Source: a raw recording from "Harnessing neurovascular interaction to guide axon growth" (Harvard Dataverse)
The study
The authors grow microvessels from human brain endothelial cells (hCMEC/D3) and human brain vascular pericytes in collagen/hyaluronan gels, for use in spinal cord repair. One part tests their barrier with 4-kDa FITC-dextran perfused through the gel, outside the vessels, with or without thrombin.

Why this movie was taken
It is one of several stage positions in device 5, inferred to be a May 2017 pilot, about day 6. Fields may overlap and need not contain a lumen. Culture condition is unknown and no thrombin is stated. Grey is 488 nm fluorescence: GFP pericytes (bright cells) and dextran (diffuse) share one channel; endothelial cells are unlabelled. Dye-excluding cells or lumens look dark. Single confocal plane, 1.24 µm/pixel, 203 frames over 132.8 min, joined across pauses; step 30 s, about 40 s from frame 128. Pump rate by file name: unknown at first, 1 µL/min from frame 67, 3 µL/min from frame 128. Perfusion onset is unrecorded. Fixed contrast, gamma 0.7; the detector saturates in part of the field. Not registered: drift can move cells out of the plane. Abrupt view changes at frames 125, 126, 174, 175, 194, 195, 200 and 201, and scattered seams, are artefacts.

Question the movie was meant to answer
How does fluorescence inside and outside cells or lumens change over time during dextran perfusion?

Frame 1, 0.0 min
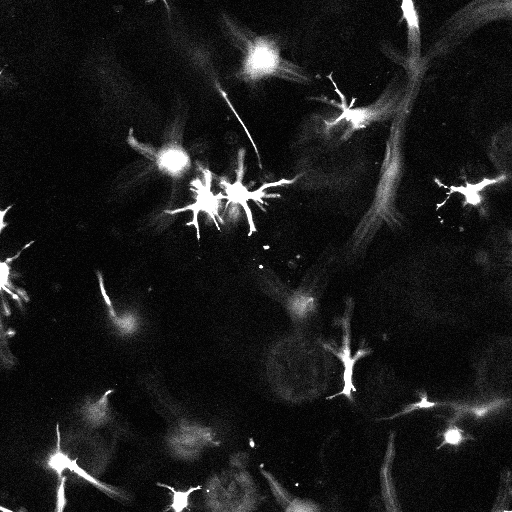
The gel is still essentially free of dextran, so this frame gives a baseline in which nearly all the light is pericyte GFP: the matrix between cells is close to black, even though dye and GFP share the channel. The pericytes have spread in the collagen/hyaluronan matrix, sending out branched, tapering processes that probably grip collagen fibres and probe for neighbours. Two stellate cells lie close enough for their processes to meet, though contact in one optical plane does not prove a junction. Other pericytes are rounder or blurred, probably because they lie above or below the plane. A long, branching, dimmer tract may be elongated pericytes following a vessel, but the endothelium is unlabelled and no lumen can be identified yet. The small bright specks are probably cell fragments or debris.

In brain capillaries, endothelial tight junctions restrict passage between cells, and pericytes help maintain that barrier. The experiment reverses the usual leak test: 4-kDa dextran, small enough to move readily through hydrated gel, is delivered outside the vessels. As it arrives, the matrix should brighten, while intact cells and any sealed lumen should stay dark against it. A lumen that later filled would suggest leakage or an open end.

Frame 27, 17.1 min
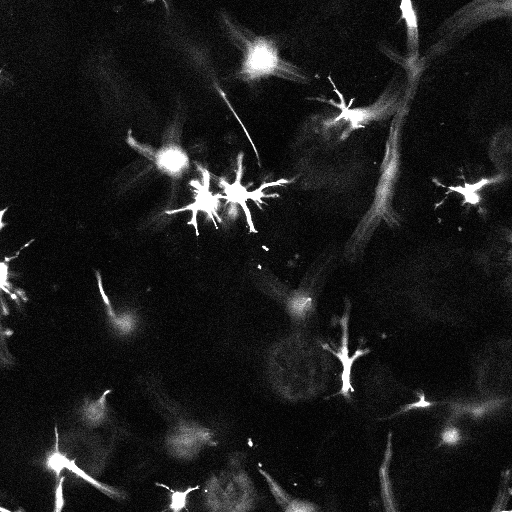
Dextran has barely begun to reach this part of the gel: the matrix between pericytes still looks almost as dark as at the start. Allowing for a pause in recording, about 15 minutes have passed, and only the gel farthest from the branching tract shows the first rise, too faint to see directly. Elsewhere in the same device the gel was already brightening from about 9 minutes, so perfusion had probably begun and the dye was still on its way here. Such a delay is expected for a tracer spreading through hydrated gel and is no evidence of a barrier. The vessels have not yet been tested, and the branching tract still shows only its initial, probably pericyte, signal.

The pericytes keep their positions relative to one another, and their main arms neither extend nor withdraw clearly, consistent with cells anchored in the matrix. One round pericyte below the elongated pair gradually dims and its short processes blur while cells elsewhere stay sharp, so slow drift out of the plane is likelier than loss of GFP or retraction. Small changes at other process tips have the same ambiguity.

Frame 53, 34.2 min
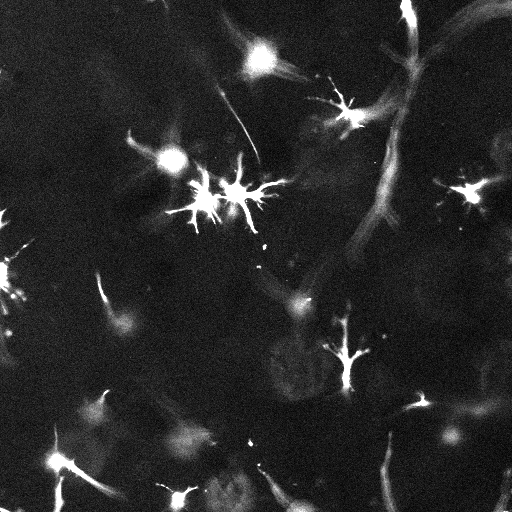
Dextran is now entering this part of the gel: the matrix between pericytes, near black for about the first 15 minutes, brightens slowly and steadily. The rise starts first on the side away from the branching tract, around the pericyte with a single long process, then three to four minutes later beyond the tract, where it also stays weaker. That gradient and delay, with no sharp front, suggest dye spreading through the hydrated matrix from that side and fit a tracer small enough to pass readily between the fibres; a uniform detector shift would not explain them. The rise starts before the 1 µL/min recording, so that setting did not trigger it.

The vessels remain essentially untested, because the surrounding dye is still too faint to outline an excluded lumen. The pericytes hold their positions and main arms. One small pericyte's thin trailing process has shortened in view, but the round cell beside it also dims, so drift out of the plane is likelier than retraction.

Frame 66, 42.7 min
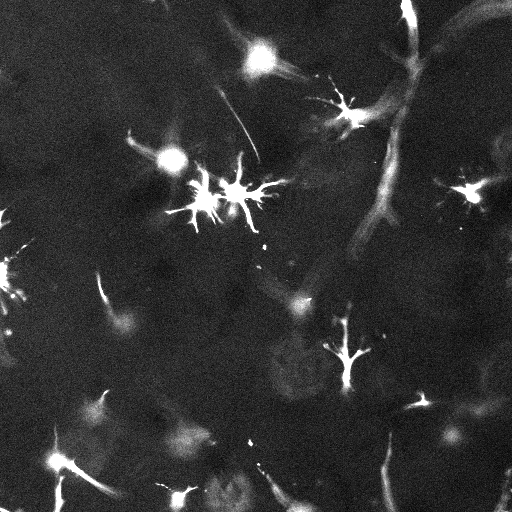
Dextran keeps accumulating in the matrix, still most strongly on the side away from the branching tract, around the pericyte with one long process. The rise is gradual and has no sharp front, as expected for a small tracer spreading through hydrated gel. It still precedes the 1 µL/min recording.

The dye is now starting to reveal what excludes it. Soft dark patches strengthen between that pericyte and the stellate pair, and beside the round pericyte above the pair, because the gel around them brightens while they lag. They are probably unlabelled endothelial cells or vessel segments partly in the plane, but single cells or denser gel could look similar. None has a clear wall, so none can yet be called a sealed lumen. The tract's own signal still masks any lumen within it.

The pericytes hold their positions and main arms. Slight thinning or beading of a few processes near the edges of the field fits focal drift better than retraction.

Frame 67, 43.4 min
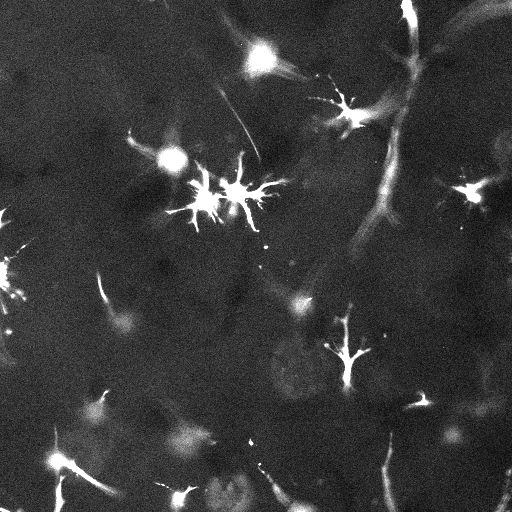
More dextran now occupies the matrix between pericytes, but loading has not sped up. The recordings on either side of this join are separated by about five minutes, and the apparent step is what the earlier slow rise would have added in that time. Dye therefore kept spreading through the gel during the pause, and the step is no sign that the 1 µL/min setting hastened delivery.

Dark patches below the stellate pair and beside the round pericyte next to it stand out a little better, as expected if unlabelled cells, vessel segments or denser gel exclude the dye while the surroundings fill. None shows a wall or closed outline, so barrier function is still untested.

The pericytes keep their shapes and positions. The forked pericyte's upper tip sharpens while blurred arms near the tract's lower end fade, which fits a slight focal shift across the pause better than growth and retraction.

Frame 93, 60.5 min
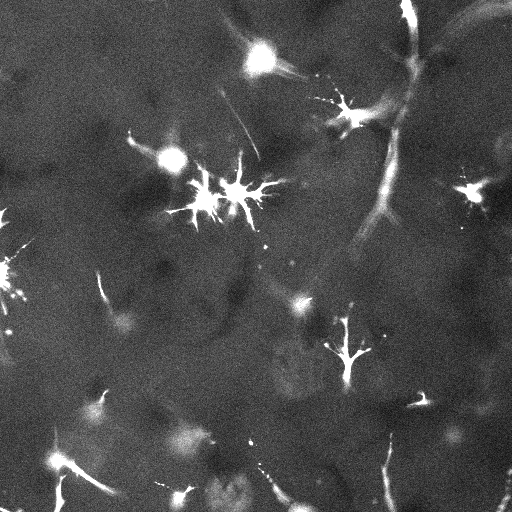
Dextran keeps filling the matrix gradually, and the gel brightens on both sides of the branching tract. The rise is nearly linear throughout this 1 µL/min recording, but it cannot separate pumped delivery from diffusion.

The brighter gel makes dye exclusion clearer. Below the stellate pair, one dark patch resolves into a slender, curved spindle with tapered ends. It stays in place as its surroundings brighten, so contrast has grown rather than a cell having moved in. Its shape suggests an elongated, unlabelled endothelial cell or a narrow vessel segment; rounder dark patches beside the round pericyte and near the forked one could be cell bodies. The spindle shows no distinct wall separate from an interior, so exclusion could reflect an intact plasma membrane rather than a sealed lumen.

The pericytes' main arms hold. The forked pericyte's upper tip breaks into spots, and other fine processes thin, which could be local retraction or focal drift.

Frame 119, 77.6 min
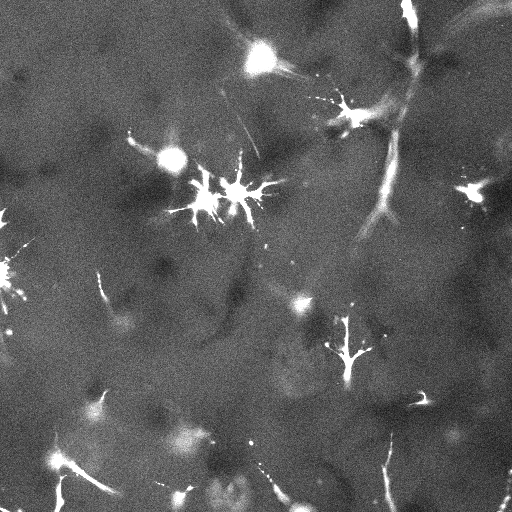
Dextran keeps accumulating in the matrix without a sharp front, and the gel farther from the tract stays somewhat brighter than that beyond it, so the dye has not evened out. Against this brighter gel the slender spindle below the stellate pair keeps its curved outline and still lags, as do dark patches beside the upper tract and the round pericytes. This persistent exclusion fits intact unlabelled cells or narrow vessel segments, but none resolves into a wall around an interior, so lumen sealing remains untested.

Some fine pericyte processes now look beaded or thinner: the stellate pair's upward arm breaks into spots near its tip, and the hooked arm of the neighbouring round pericyte thins, while both cell bodies stay put and remain bright. That makes local thinning or partial retraction more plausible than focal drift alone, though a small focal shift could still thin such fine arms. Possible causes include imaging stress or altered adhesion; the movie cannot distinguish them. The isolated thin process also fades, partly because dextran reduces its contrast.

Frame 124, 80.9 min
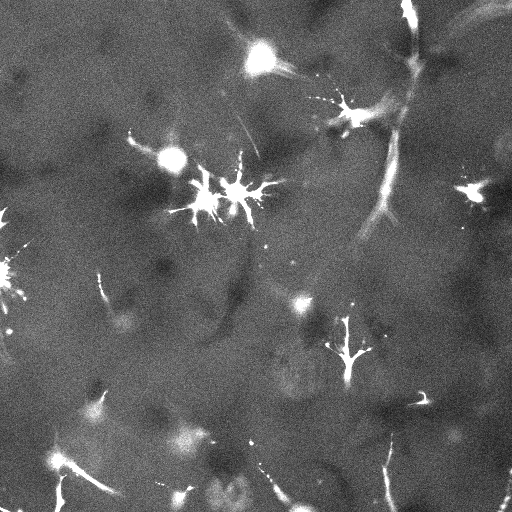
Dextran is still loading the matrix at its earlier pace. The gel on both sides of the branching tract gains about five per cent in these two and a half minutes, too little to notice by eye but no slower than before, so delivery and clearance have not come into balance. The slender spindle below the stellate pair and the dark patches beside the round pericytes still exclude dye, with no sudden filling. That fits intact cell membranes or closed vessel segments, but without a resolved wall and interior it is still not a test of lumen sealing.

The pericytes stay anchored. The stellate pair's upward arm remains beaded and its neighbour's hooked arm remains thin, but neither shortens further, so there is no sign of rapid, progressive retraction. The isolated thin process does lose visibility along its upper half while its lower end stays in place. Because it is so fine, a slight focal shift could explain this as well as local thinning.

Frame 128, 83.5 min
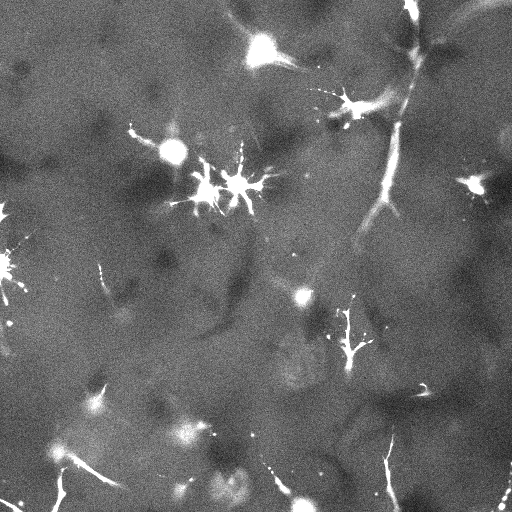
Dextran in the matrix is brighter at the end of the interval, but it has loaded no faster. Almost nine minutes went unrecorded before the 3 µL/min recording began, and the rise across that gap is no larger than the earlier slow pace would give. Spreading therefore continued during the pause, with no burst when the higher flow rate was set.

The brighter gel and a slightly different focal plane define the excluded structures better. The spindle below the stellate pair now shows a longer, curved lower tail, and slender dark bands are clearer beside the forked pericyte and below the small hooked one. Elongated endothelial cells or thin vessel segments are plausible, but none shows a wall around a separate interior, so sealing remains untested.

The isolated thin process almost vanishes, and the stellate pair's side arm changes, abruptly when the view returns after a one-frame jump to other pericytes in dimmer gel. That favours a focal shift over thinning. The pericyte bodies and main arms persist, including the still-beaded upward arm.

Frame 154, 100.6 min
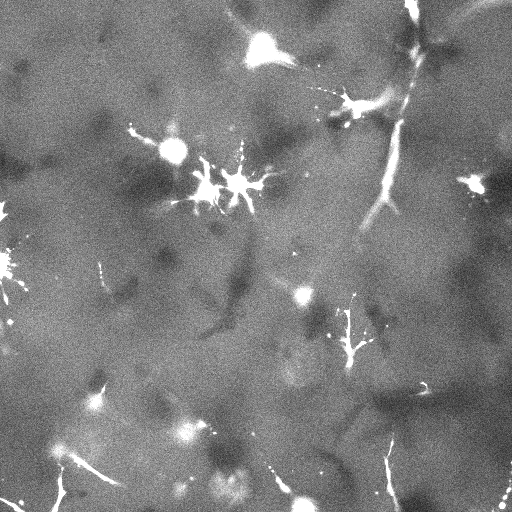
Dextran keeps building up in the matrix, gradually and without a sharp front, at essentially the pace it had under 1 µL/min. Delivery still outpaces local loss, but tripling the set flow rate has not visibly hastened it, so spread through the gel or the supply upstream probably limits loading here. The gel between the stellate pair and the branching tract fills noticeably, while the far side of the tract still lags.

Excluded structures stand out more: the spindle below the stellate pair, the broad band beneath the small hooked pericyte, and dark zones beside the tract, including a narrow strip along its shaft. That strip could be unlabelled endothelium with pericytes lying along it, but it shows no separate wall and interior, so sealing remains untested. None of these structures visibly fills.

The pericyte bodies stay anchored. The stellate pair's upward arm, the isolated thin process and the tract's slender upper segment look more beaded, suggesting local thinning, though slight drift continues and could contribute.

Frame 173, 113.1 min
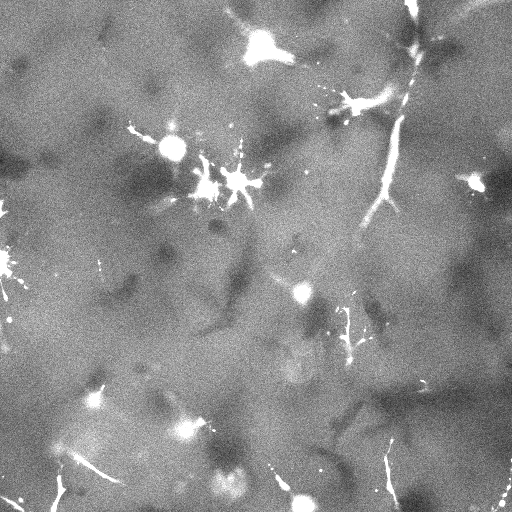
Dextran is still loading the matrix at the same slow, nearly constant pace, most noticeably between the stellate pair and the branching tract, while the gel along the tract's far side stays darker. Supply therefore still exceeds local loss.

The excluded structures gain definition without filling: the spindle persists, and a small round body below the stellate pair and a short rod below the hooked pericyte have sharper outlines. Light within the spindle keeps a constant fraction of that in the gel around it, as expected if it is mostly blurred dye from above and below. They look like intact unlabelled cells or narrow vessel segments, but with no wall distinguishable from an interior, lumen sealing remains untested.

The pericytes change in opposite ways. The forked pericyte thins along its trunk and branches, the hooked one fades, and the stellate pair's side arms fragment, yet the tract's lower fork and a round pericyte's faint process become clearer. Cells at different depths passing out of and into the plane would explain this mixture, so slow focal drift probably accounts for much of the apparent thinning. Local retraction of the stellate arms remains possible, since their cell bodies stay bright and in place.

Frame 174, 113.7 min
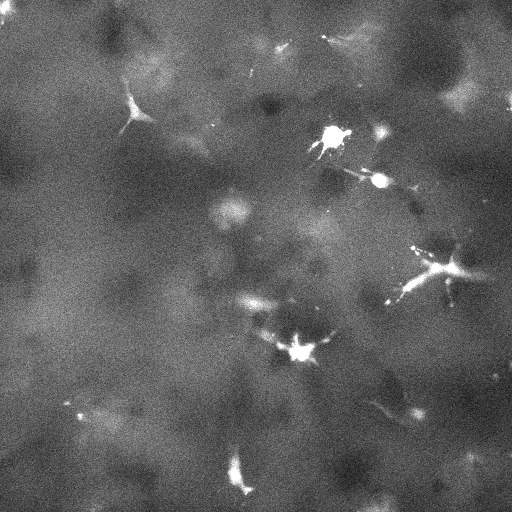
The tissue has not rearranged. After a two-minute break in recording, the stellate pair, the branching tract and the spindle are all replaced by different pericytes, far faster than cells could migrate or retract, so this is a jump to another depth or position. The dimmer matrix is therefore not dextran washing out.

This is the same set of pericytes that flashed into view for one frame near the end of the 1 µL/min recording, and its matrix is about 1.7 times brighter than it was then. Over the same time the original plane's matrix brightened about 1.8 times, so dextran has been loading both in step. Its pericytes range from rounded with short arms to three-armed and widely branched. The widely branched cell has beaded process tips, so beading is not peculiar to the stellate pair, though its cause remains unknown. A large, rounded dark zone near the upper edge was also dark at the first visit and is still less than half as bright as the gel near it. It could be a dye-excluding vessel, a cell cluster or poorly filled gel; without a resolved wall, it does not test lumen sealing.

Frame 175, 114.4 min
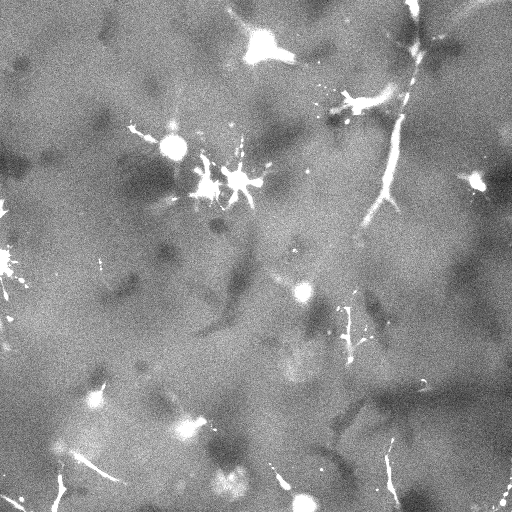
The gel and its cells have not changed abruptly: the original plane is back, with the stellate pair, the branching tract and the curved spindle in their familiar arrangement. That confirms the previous frame was a brief jump elsewhere, so the brighter matrix here is not sudden dextran loading, and the 40-second step says nothing about delivery or leakage.

The surrounding gel still holds plenty of dextran, while the spindle and the small round body below the stellate pair remain dark. Beneath the hooked pericyte, the end of the broad excluded band meets a short rod, and beyond it a curved limb begins, with only a very faint thread across the gap. The arrangement suggests endothelial cells aligned in a cord or a thin vessel segment, but separate cells could look the same, and no wall separates from an interior, so sealing is still untested.

The pericytes remain anchored. The stellate pair's upward arm and the tract's upper segment are still beaded, with no clear sign that either has newly retracted.

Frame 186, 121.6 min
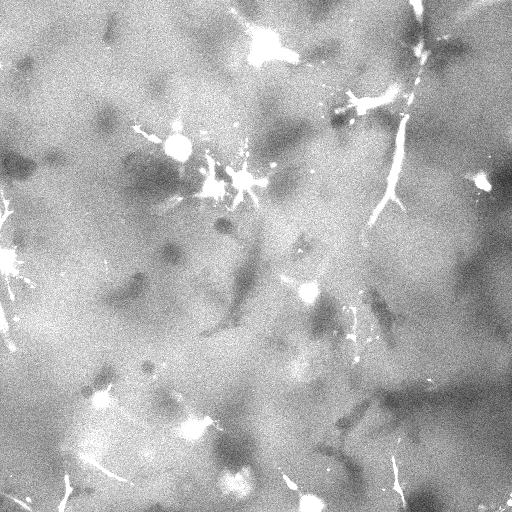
Dextran loading of the matrix speeds up abruptly here: the gel keeps its slow pace until about 117 minutes, then brightens roughly ten times faster by the end of the interval. The surge starts on the side away from the branching tract and is weaker beyond it. Neighbouring fields of the same device brighten from the same minute, so something changed across the device rather than in this patch of gel. Cells dominated by GFP brighten far less than the gel, which argues against a change in detection. More concentrated or faster-flowing dye is probably arriving; the sample also begins to slide sideways, as a flow disturbance might cause. The long delay since the 3 µL/min recording began makes that setting an unlikely trigger.

The spindle, the small round body and the curved limb below the hooked pericyte stay darker than the filling gel. They brighten in proportion to it, as blurred dye above or below them would, so this does not show leakage. Beside the forked pericyte, an excluded spindle sharpens and shows a small side projection, probably an unlabelled cell, while that pericyte's trunk breaks into spots and the hooked one fades further. This mixture favours focal drift over retraction. No lumen is resolved, so sealing remains untested.

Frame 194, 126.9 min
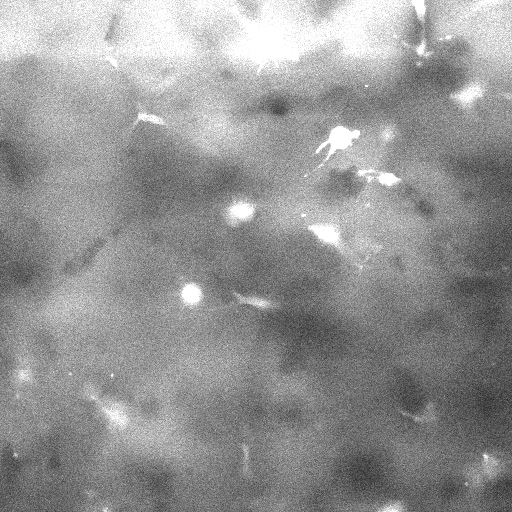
Dextran loading of the matrix stays fast until about 125 minutes, and its pattern reverses: the gel on the side first reached begins to slow, while the gel beyond the branching tract now rises fastest. That order fits a pulse of more concentrated dye crossing the field, perhaps partly carried by flow. Much of the gel around the stellate pair reaches detector saturation, which hides its true rate.

The spindle, the curved limb and the broad excluded band keep their shapes as the gel floods. All three brighten by about 35 to 45 per cent, in step with unsaturated gel around them, as blurred dye above or below would produce; they do not catch up with the gel, and no wall and interior separate, so sealing remains untested. The pericytes' fine processes vanish mainly because the surrounding dextran matches their GFP, which is not evidence of retraction.

In the last two frames the view slides off the original plane. In the first, the image changes gradually: the upper round pericyte becomes star-shaped and the other pericytes fade in around it, as expected when focus sweeps through depth. By the last, only a strip beyond the stellate pair is original; its darker gel belongs to another depth, so dextran has not washed out.

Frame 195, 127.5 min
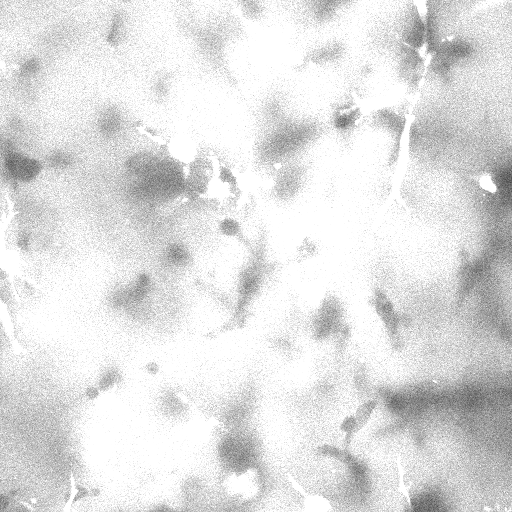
The matrix has not flooded within 40 seconds: the view has returned to the original plane, with the stellate pair, branching tract and curved spindle in their usual places. The narrow strip that stayed in view was already similarly bright, so this step carries no rate information. The earlier dextran loading has persisted and grown since this plane was last seen whole two minutes before, most of all beyond the tract, which has nearly caught up except toward the outer edge of the field. Much of the matrix is at detector saturation.

Against that dye, unlabelled bodies stand out as dark shapes. The spindle keeps its tapered ends; the small round body below the stellate pair reaches toward it with a thin tail; and lower down a short rod ending in a round knob seems to link by a thin thread to the curved limb. Such chains suggest connected endothelial cells or thin sprouts, though separate cells overlapping in blur could look alike. Continued exclusion argues against widespread membrane failure, but without a clear wall and interior, lumen sealing remains untested.

The pericytes stay anchored; the tract's shaft and lower fork remain continuous, while finer processes are lost in the dye.

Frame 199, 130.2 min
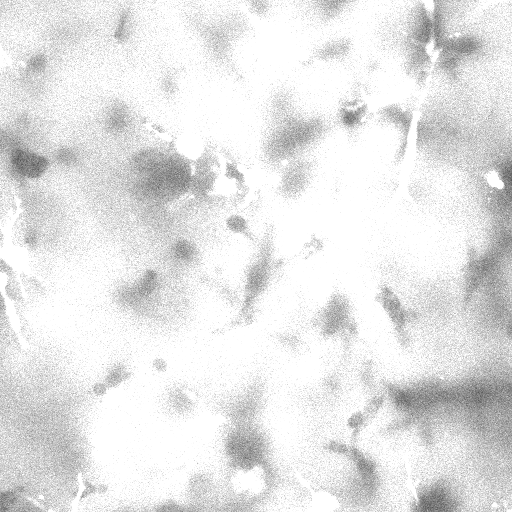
Dextran is still loading the matrix, but slowing toward a plateau. The gain is clearest where the detector is not yet saturated, above all beyond the branching tract, which has now filled to the level of much of the gel on the other side; only its outer edge remains less filled. Most of the gain comes early in the interval, partly during a one-minute pause. The brief dark strip at 129.5 min is another plane, not washout.

The excluded cells persist. The small round body below the stellate pair is now a sharp oval, and its short tail toward the spindle was already there at the start, so the tail is better focused rather than newly extended. The short rod near the curved limb keeps the same brightness relative to its surroundings. Its centre is slightly paler than its edge, a faint hint of a wall and lumen, but it does not progressively fill. The apparent softening of dark structures comes from gel saturating around them and from drift, so it is not evidence of dye leaking in, and sealing remains untested.

The pericytes stay anchored as the whole field shifts slightly. Parts of the tract's shaft and lower fork lose contrast, more likely from drift and bright dye than from retraction.

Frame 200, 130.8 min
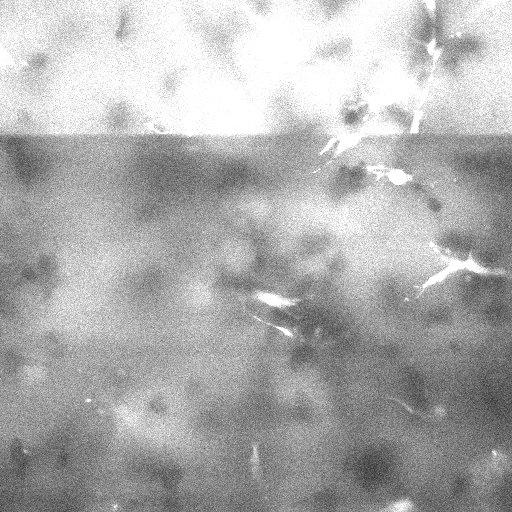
The dextran-filled gel has not emptied. About three-quarters of the view jumps to the other plane within one 40-second step, far too fast for cells to move or dye to wash out. In the strip that remains, beyond the stellate pair, the matrix is still near saturation, the upper tract persists and dark bodies still exclude dye.

The other plane's pericytes are the ones seen at the earlier jumps, so it has its own history: its matrix glows less than the original plane's but about twice as brightly as at 111.6 min, so the late dextran surge reached it too. Its constant lag probably reflects greater depth, where less light returns, or slower filling. Its pericytes include a three-armed cell with sharp, continuous processes, and two elongated cells flanking the edge of a blurred, dye-poor zone. Such a pairing could be pericytes lying along an unlabelled vessel, but the zone shows no wall. Near another bright pericyte, a thin dark strand ends in a small round body, probably an unlabelled cell with a process. Lumen sealing remains untested.

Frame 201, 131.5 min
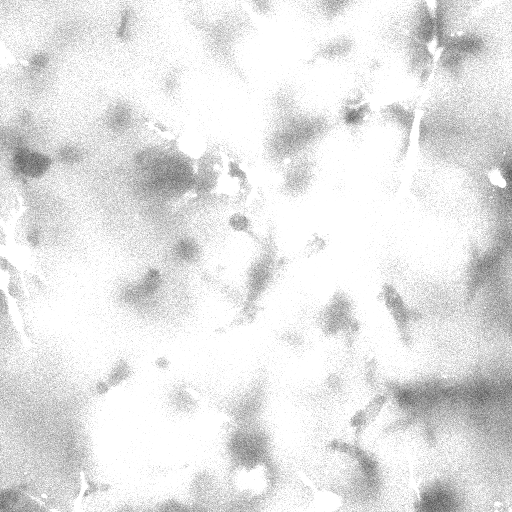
Dextran still fills the matrix around the original cells. The view has returned from the other plane, so the apparent flooding within 40 seconds is not delivery. The strip beyond the stellate pair, visible in both frames, is essentially unchanged, and unsaturated gel beyond the tract is no brighter than 80 seconds ago, so loading has nearly stopped.

The unlabelled structures continue to exclude dye. The oval body keeps its short tail toward the spindle, consistent with a cell holding a process. The short rod near the curved limb is still distinguishable: it runs from the tip of the broad excluded band to a darker knob, and a faint thread continues toward the limb. This arrangement suggests a thin endothelial sprout or a chain of cells. The rod's middle is paler than its edges, which could mean a narrow lumen containing dye, but blurred dye above or below a thin cell would look the same. With no filling sequence to follow, neither sealing nor leakage is shown.

The pericytes stay anchored, with the tract's shaft continuous.

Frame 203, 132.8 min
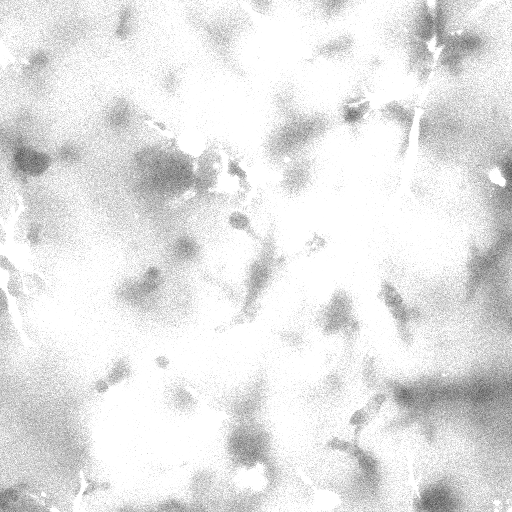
Dextran has levelled off in the matrix. Saturation hides the brightest gel, but areas still within range, including the lower gel beyond the tract, are also flat, and neighbouring fields of the same device that never saturated have flattened too. The gel now seems close to a new balance of supply and spread, with the field's outer edges still less filled.

The unlabelled cells keep excluding dye as slow focal drift sharpens some and softens others. The oval body's tail reaches the spindle, and the spindle's side knob points along a faint dotted line toward a small speckled body. Both links were visible minutes earlier, so dye and focus have revealed them rather than new growth. They may be endothelial cells joined by thin processes, though overlap in blur remains possible. The short rod keeps its paler middle between darker edges without filling further, so the hint of a narrow lumen stays only a hint.

The pericyte bodies stay anchored. Overall, the movie shows a long, slow and nearly constant extravascular loading of dextran, then a sudden device-wide surge and a plateau, with persistent exclusion by many structures, consistent with intact membranes. Without a resolved lumen, it does not measure vessel permeability.

